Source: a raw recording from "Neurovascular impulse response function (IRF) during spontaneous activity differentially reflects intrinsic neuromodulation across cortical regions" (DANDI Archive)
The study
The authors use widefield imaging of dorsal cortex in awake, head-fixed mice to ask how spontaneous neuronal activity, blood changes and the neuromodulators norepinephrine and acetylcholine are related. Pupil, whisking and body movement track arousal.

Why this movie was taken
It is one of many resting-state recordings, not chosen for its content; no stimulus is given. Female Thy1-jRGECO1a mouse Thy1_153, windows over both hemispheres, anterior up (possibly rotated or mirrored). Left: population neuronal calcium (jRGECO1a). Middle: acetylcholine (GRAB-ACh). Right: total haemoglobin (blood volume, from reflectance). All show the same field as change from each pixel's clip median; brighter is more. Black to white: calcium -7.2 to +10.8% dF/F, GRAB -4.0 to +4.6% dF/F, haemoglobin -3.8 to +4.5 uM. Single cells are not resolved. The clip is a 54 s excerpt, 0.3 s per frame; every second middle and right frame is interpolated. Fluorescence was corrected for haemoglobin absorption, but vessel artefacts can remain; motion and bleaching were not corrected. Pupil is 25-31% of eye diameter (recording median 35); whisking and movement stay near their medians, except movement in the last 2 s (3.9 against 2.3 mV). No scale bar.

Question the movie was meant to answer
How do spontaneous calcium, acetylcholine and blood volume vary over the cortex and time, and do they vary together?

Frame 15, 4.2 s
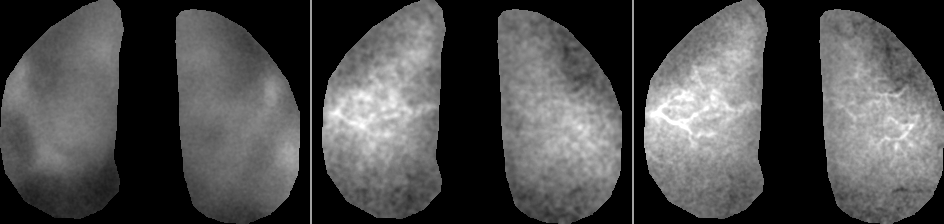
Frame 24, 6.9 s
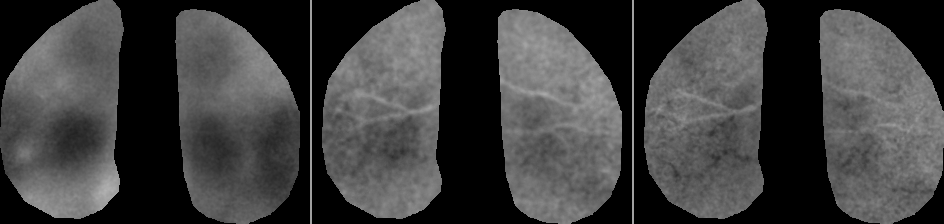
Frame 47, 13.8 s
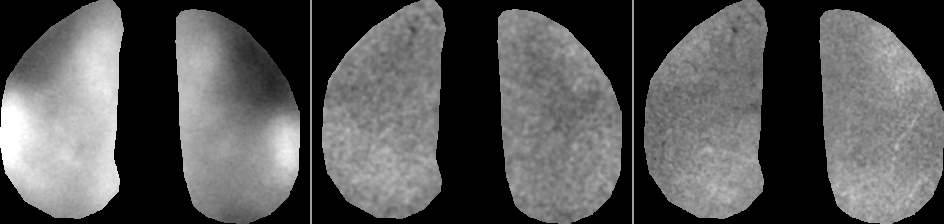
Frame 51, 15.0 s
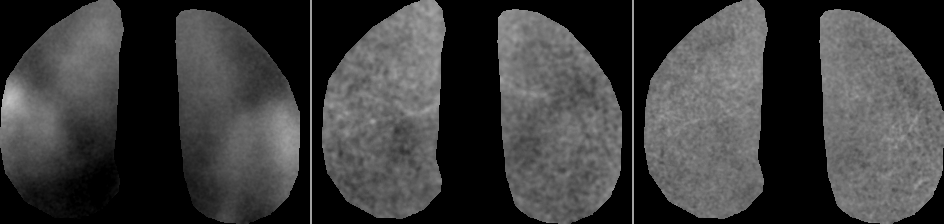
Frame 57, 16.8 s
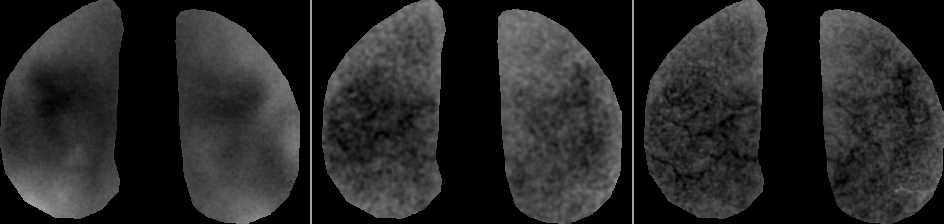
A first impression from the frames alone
Blood response does not scale with the peak of the calcium burst. Similar or stronger calcium bursts get very different vascular answers. The moderate burst near 3.3 s is followed at 4.2 s by strongly filled arterial trees. The very strong burst at 13.8 s brings only slight, short filling, and those at 43.5 and 50.7 s bring little. The largest filling (29.1 s) follows a run of firing from 27.0 to 28.2 s, including a broad, almost featureless plateau at 27.6 s. Vessels may therefore integrate duration rather than peak, or their gain may be set by pre-existing tone, vasomotion phase or norepinephrine, which was not imaged here. A fixed haemodynamic response may fail even within one quiet minute.

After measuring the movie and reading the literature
Blood volume roughly follows summed activity, not peaks
In this one quiet minute the level of blood volume across the mouse cortex roughly follows activity summed over the previous one to three seconds, which explains much but not all of why similar brief bursts are followed by different vessel filling; five other clips did not show this fit.

The first reader saw similar calcium bursts followed by different vessel filling and suggested that a fixed haemodynamic response may fail within one quiet minute.

What counts against my own reading comes first. The decisive test, a kernel fitted to the full run at 10 Hz, could not be run. In the five other clips opened, no calcium kernel predicted blood volume (0 of 5), so everything below holds for one clip. Of the five named bursts, three are predicted within 0.25 uM when left out of the fit; 13.8 and 27-28.2 s are not. Over 21 bursts the kernel beats a constant in 16 but a peak-only predictor in just 10, and the advantage of summed calcium over peak has a bootstrap range of -0.03 to 0.39. Rises, as opposed to levels, are poorly fitted (r 0.16 all-cortex).

Part of the observed contrast is real. In the left middle cortex, where the arterial trees fill, the bursts at 3.3 and 13.8 s share a peak of 6.9%, yet blood volume reaches 2.28 and 1.38 uM. The first burst lasts 1.2 s after high activity; the second lasts 0.3 s after a trough. So the first was not moderate there. Nor was the 13.8 s response slight: over all cortex it exceeds that at 3.3 s. The bursts at 43.5 and 50.7 s are mostly single-frame, and the largest filling follows the long run to 28.2 s.

A slow linear filter produces much of this without any change in gain. A kernel peaking near 1.2 s explains 58% of regional variance in sample and 48% cross-validated; no circular shift of calcium does as well globally (0 of 48). Duration matters, if at all, in the ordinary sense of summation.

The residue is clear. Blood volume outlasts calcium to 31 s while large vessels fill late. Two bilateral swings, at 13-17 and 39-42 s, are unexplained; the first begins before the 13.8 s spike, so the case named as under-responding exceeds the prediction. Arousal, norepinephrine or vasomotion are possible, untested causes.

Could processing produce it? In part. Calcium was taken every third frame without averaging, and thinning it again moves the fit (R2 0.39 to 0.40 or 0.25), so peak heights are unreliable. Haemoglobin interpolation, clip-median subtraction and a 54 s excerpt also limit the test.

Convolution-like coupling in such mice is in print (PMC10592480), as are global blood fluctuations (PMC4922613), and kernel failure under arousal is the source's own topic. Little is left as new.

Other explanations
1. Global non-calcium drive (arousal, norepinephrine, vasomotion) added to the kernel; about 0.6 for the two residual swings, and probably part of the 13.8 s response. For: left-right HbT r 0.97, and HbT rises from 12.6-13.2 s, before the 13.8 s burst. All-cortex r goes from 0.76 to 0.85 without 12.5-19 and 38.5-43.2 s, an exclusion chosen after seeing residuals. One of two swings coincides with small whisking and movement bins (38-40 s). Against: residual against pupil r -0.18 (-0.36 with pupil 2 s ahead), although raw HbT and calcium both track pupil (-0.68, -0.71). Norepinephrine was not imaged: untested.

2. Supralinear integration or gain that outlasts firing; about 0.2. For: 27-30 s underpredicted, HbT high to 31 s; the rectified-square model gives a higher global r (0.76 against 0.68) at equal regional R2 (0.48). Against: one event; no relation to width; a longer kernel or late filling of large vessels would do the same.

3. Gain set by prior blood level; about 0.1. Rise against prior HbT r -0.05 all-cortex, -0.08 to -0.52 in regions, partly expected from regression to the mean.

4. Undersampled calcium makes single peaks unreliable and may exaggerate the mismatch; about 0.5 as a contributor. Halving the sampling again changes global R2 from 0.39 to 0.40 or 0.25 depending on phase, so sampling alone can move the fit. Needs the 10 Hz data.

5. Acetylcholine: not readable. The sensor raises R2 to 0.75 but its panel shows vessels and correlates with HbT at zero lag (r 0.85).

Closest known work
Nearest opened: PMC10592480 (passages). Awake Thy1-jRGECO1a mice, wide-field calcium and HbT; says the relation to a low-passed, delayed neural signal is mathematically consistent with convolution by a gamma-shaped response; uses 1.5 s lag. Same in general form. Left over: only a burst-by-burst check in one clip, which is not a new finding.
- Dandiset 001543 record (opened): same dataset; fixed kernel and its failure at high arousal. No burst comparison stated.
- PMC4922613 (passages): awake mouse visual cortex; global haemodynamic component, 14% explained by pupil. Resembles the residual swings; no calcium.
- PMC7758068 (abstract; passages): larger HbT changes and coherence in NREM sleep. Sleep was not scored here.
- PMC6284571 (passages): transient calcium coactivations become similar haemodynamic patterns; no duration comparison.
- PMC11792086 (passages): resting coupling by area; different question.
- PMC5816345, PMC3225054: tried, not in the collection; leads only.

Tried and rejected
- Square-root, binary, rectified-square and linear-plus-square calcium: R2 0.42, 0.33, 0.48, 0.49 against linear 0.48.
- Residual against burst width: all-cortex r -0.31, regions -0.22 to 0.18; against peak: 0.10 all-cortex, regions 0.04 to 0.45.
- HbT rise over 1731 regional bursts: r with peak 0.25, with prior mean calcium 0.03, which goes against integration for rises.
- Free-form kernel: global cross-validated r 0.60 against 0.71 for gamma.
- Bootstrap of mean-over-peak advantage: includes zero.
- Sensor as predictor: rejected because of vessel contamination.
- Other movies: kernel failed in 5 of 5; they do not replicate the account.
- Not runnable: full 10 Hz run, norepinephrine in this mouse.

